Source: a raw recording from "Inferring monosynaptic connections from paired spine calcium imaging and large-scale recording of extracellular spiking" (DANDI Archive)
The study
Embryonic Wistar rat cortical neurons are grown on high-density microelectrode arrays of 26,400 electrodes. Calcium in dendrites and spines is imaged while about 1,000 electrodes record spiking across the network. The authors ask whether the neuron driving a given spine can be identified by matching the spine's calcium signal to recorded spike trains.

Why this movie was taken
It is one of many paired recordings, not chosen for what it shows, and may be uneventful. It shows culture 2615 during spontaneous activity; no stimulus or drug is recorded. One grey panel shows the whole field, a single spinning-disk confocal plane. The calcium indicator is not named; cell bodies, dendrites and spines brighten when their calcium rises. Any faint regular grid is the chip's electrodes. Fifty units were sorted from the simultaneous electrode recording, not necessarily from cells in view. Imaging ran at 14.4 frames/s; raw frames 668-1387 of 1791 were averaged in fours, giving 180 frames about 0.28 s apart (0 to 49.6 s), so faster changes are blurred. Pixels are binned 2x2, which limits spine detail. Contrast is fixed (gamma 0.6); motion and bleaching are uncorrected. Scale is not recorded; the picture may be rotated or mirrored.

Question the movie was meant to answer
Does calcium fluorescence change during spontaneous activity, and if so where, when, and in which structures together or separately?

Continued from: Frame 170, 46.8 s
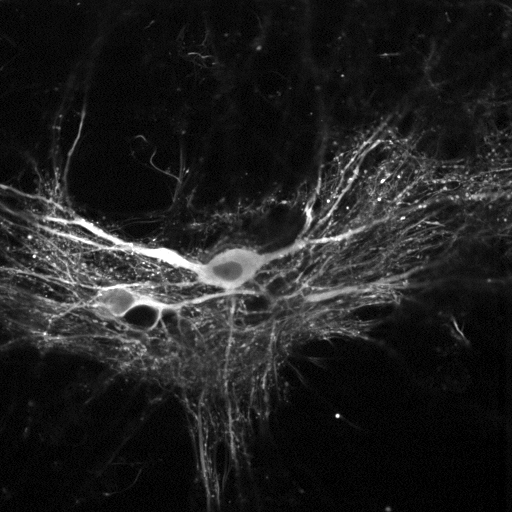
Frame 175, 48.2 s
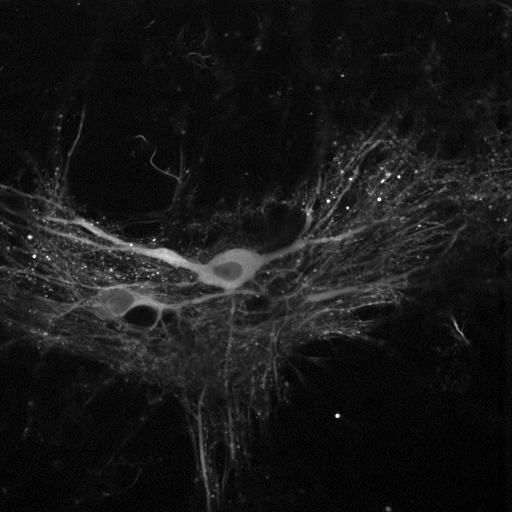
The network falls quiet after the 46.8 s burst, and both neurons clear calcium with no new event by 48.2 s. Fine neurites and the smaller neuron's process lose most of their extra signal by 47.4 to 47.7 s. The large neuron's stout dendrite dims more slowly, and its swollen base is still slightly raised at 48.2 s, repeating the earlier order of recovery in thin and thick compartments.

The familiar punctum on that dendrite emerges from the shaft by 47.1 to 47.4 s and remains distinct at 48.2 s, again fitting prolonged calcium in a spine or bouton.

The elongated punctum in the fascicle beyond the opposite dendrite behaves the same way: it is still near twice its resting contrast at 48.2 s, after neighbouring neurites have recovered. Slow clearance or prolonged NMDA-receptor entry could keep it bright. The round puncta around it regain only the few per cent of contrast lost against the bright neurites, so they give no sign of a delayed synaptic signal. A general focus shift would have changed both groups together, and does not explain the difference.

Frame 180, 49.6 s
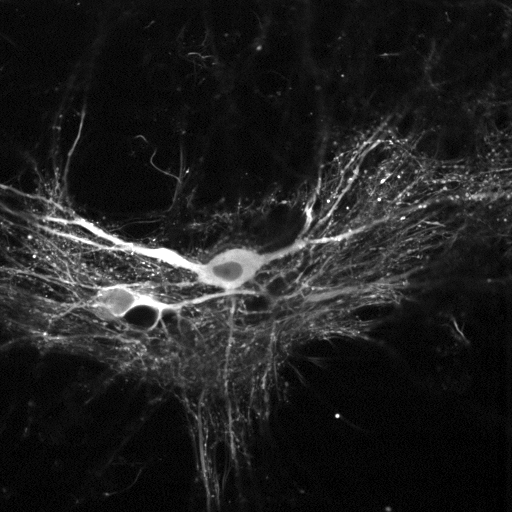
The network fires another strong burst about 2.5 seconds after the last began, the shortest interval seen. Any minimum recovery wait must therefore be shorter than I implied, and a short gap does not always weaken the next event, as it might have done at 7.2 s. The large neuron's stout dendrite was still dimming until about 48.8 s, and its punctum had weakened. Fine neurites may lift slightly at 49.0 s; by 49.3 s calcium is clearly up in dendrites and neurites across the fascicle, and by 49.6 s much higher in both neurons. The stepwise climb fits continued spiking, perhaps with calcium adding to an incompletely cleared remainder, but slow indicator binding is possible. The large soma again rises less than its dendrite, and the hooked process hardly responds.

The elongated punctum beyond the opposite dendrite had fallen most of the way to rest by 49.0 s and brightens again with this burst, repeating its link to network firing. The round puncta beside it lose only a few per cent of contrast, and the detached fragment had already dimmed before the burst began, so a focus shift is not needed to explain the active one. Recording ends with calcium still high, so recovery is unseen.

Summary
This dissociated cortical network alternates between quiet periods and population bursts. Recurrent excitation probably drives spikes through both labelled neurons, where voltage-gated channels and synaptic receptors admit calcium that pumps and exchangers then remove. After about four quiet seconds, calcium rose across both cells and the surrounding neurites at 4.2 s, and again at about 10.5, 15.8, 22.2, 28.8, 37.1, 42.1, 46.8 and 49.3 s, each beside a recorded peak of network firing. A weaker event at 7.2 s raised the smaller neuron's signal by about 70% and the large soma's by about 25%. Fainter rises of about 2 to 6% at 1.1, 6.1, 14.1 and 32.4 s involved the large neuron but not the smaller one.

Strong-burst intervals ranged from about 2.5 to 8.4 s, so no fixed recovery time sets the pace; in disinhibited cortical cultures, intervals fit chance firing with a refractory period and adaptation over 2 to 8 s (PMC3795681). Each rise took one or two averaged frames, too fast to reveal an origin. Fine neurites lost four-fifths of their rise in about 0.5 s, the smaller cell's cytoplasm in 0.9 s, and the large soma and stout dendrite in roughly 1.1 to 1.4 s with a tail beyond two, though display clipping at the dendrite's peak makes its time approximate. The large neuron's nucleus rose and recovered more slowly still. Baselines faded by about 10% or less in the cell bodies. The last burst was still high at 49.6 s.

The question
Yes: calcium changes clearly and repeatedly during spontaneous activity. Somata, dendrites and many neurites rise together in the nine strong bursts; 46.3 to 46.8 s and 49.0 to 49.6 s show this well, against quiet frames at 26.0 and 41.0 s. They separate at 7.2 s, when the two neurons respond unequally, in the faint large-neuron events, and during recovery, when thin processes clear first (4.2 to 5.0 s, 37.4 to 39.3 s). Small structures also act separately. A punctum on the large neuron's dendrite and an elongated one beyond its opposite dendrite outlast the bursts and respond fully at 7.2 s, while several round puncta never respond. Two local events occur between bursts: paired beads at 13.6 to 13.9 s and separate spots at 18.8 s. Whether these are spines or boutons is unresolved, and no presynaptic partner can be identified from images alone.

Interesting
First, the two neurons are recruited separately in small events: mainly the smaller at 7.2 s, and the large alone of the pair at 1.1, 14.1 and 32.4 s. Different subnetworks, or inhibition holding one cell near threshold, could explain this. Confidence is high for 7.2 s, moderate for the faint rises. Matching sorted units to each event, then blocking GABA-A receptors, would test it.

Second, the spots at 13.9 and 18.8 s rose while the cells and shafts around them stayed nearly level. Their paired, spaced arrangement suggests boutons on single firing axons, yet input from one cell to several spines could look alike. Confidence is high that they are local, low in their identity. Unaveraged imaging, a postsynaptic marker, APV and matching to single sorted units would help.

Third, the hooked process hardly responded in any burst while a nearby neurite more than doubled. It may belong to a silent, unhealthy or non-neuronal cell; confidence is moderate that it is unresponsive. Tracing it, staining for cell type and depolarising with potassium would distinguish these.

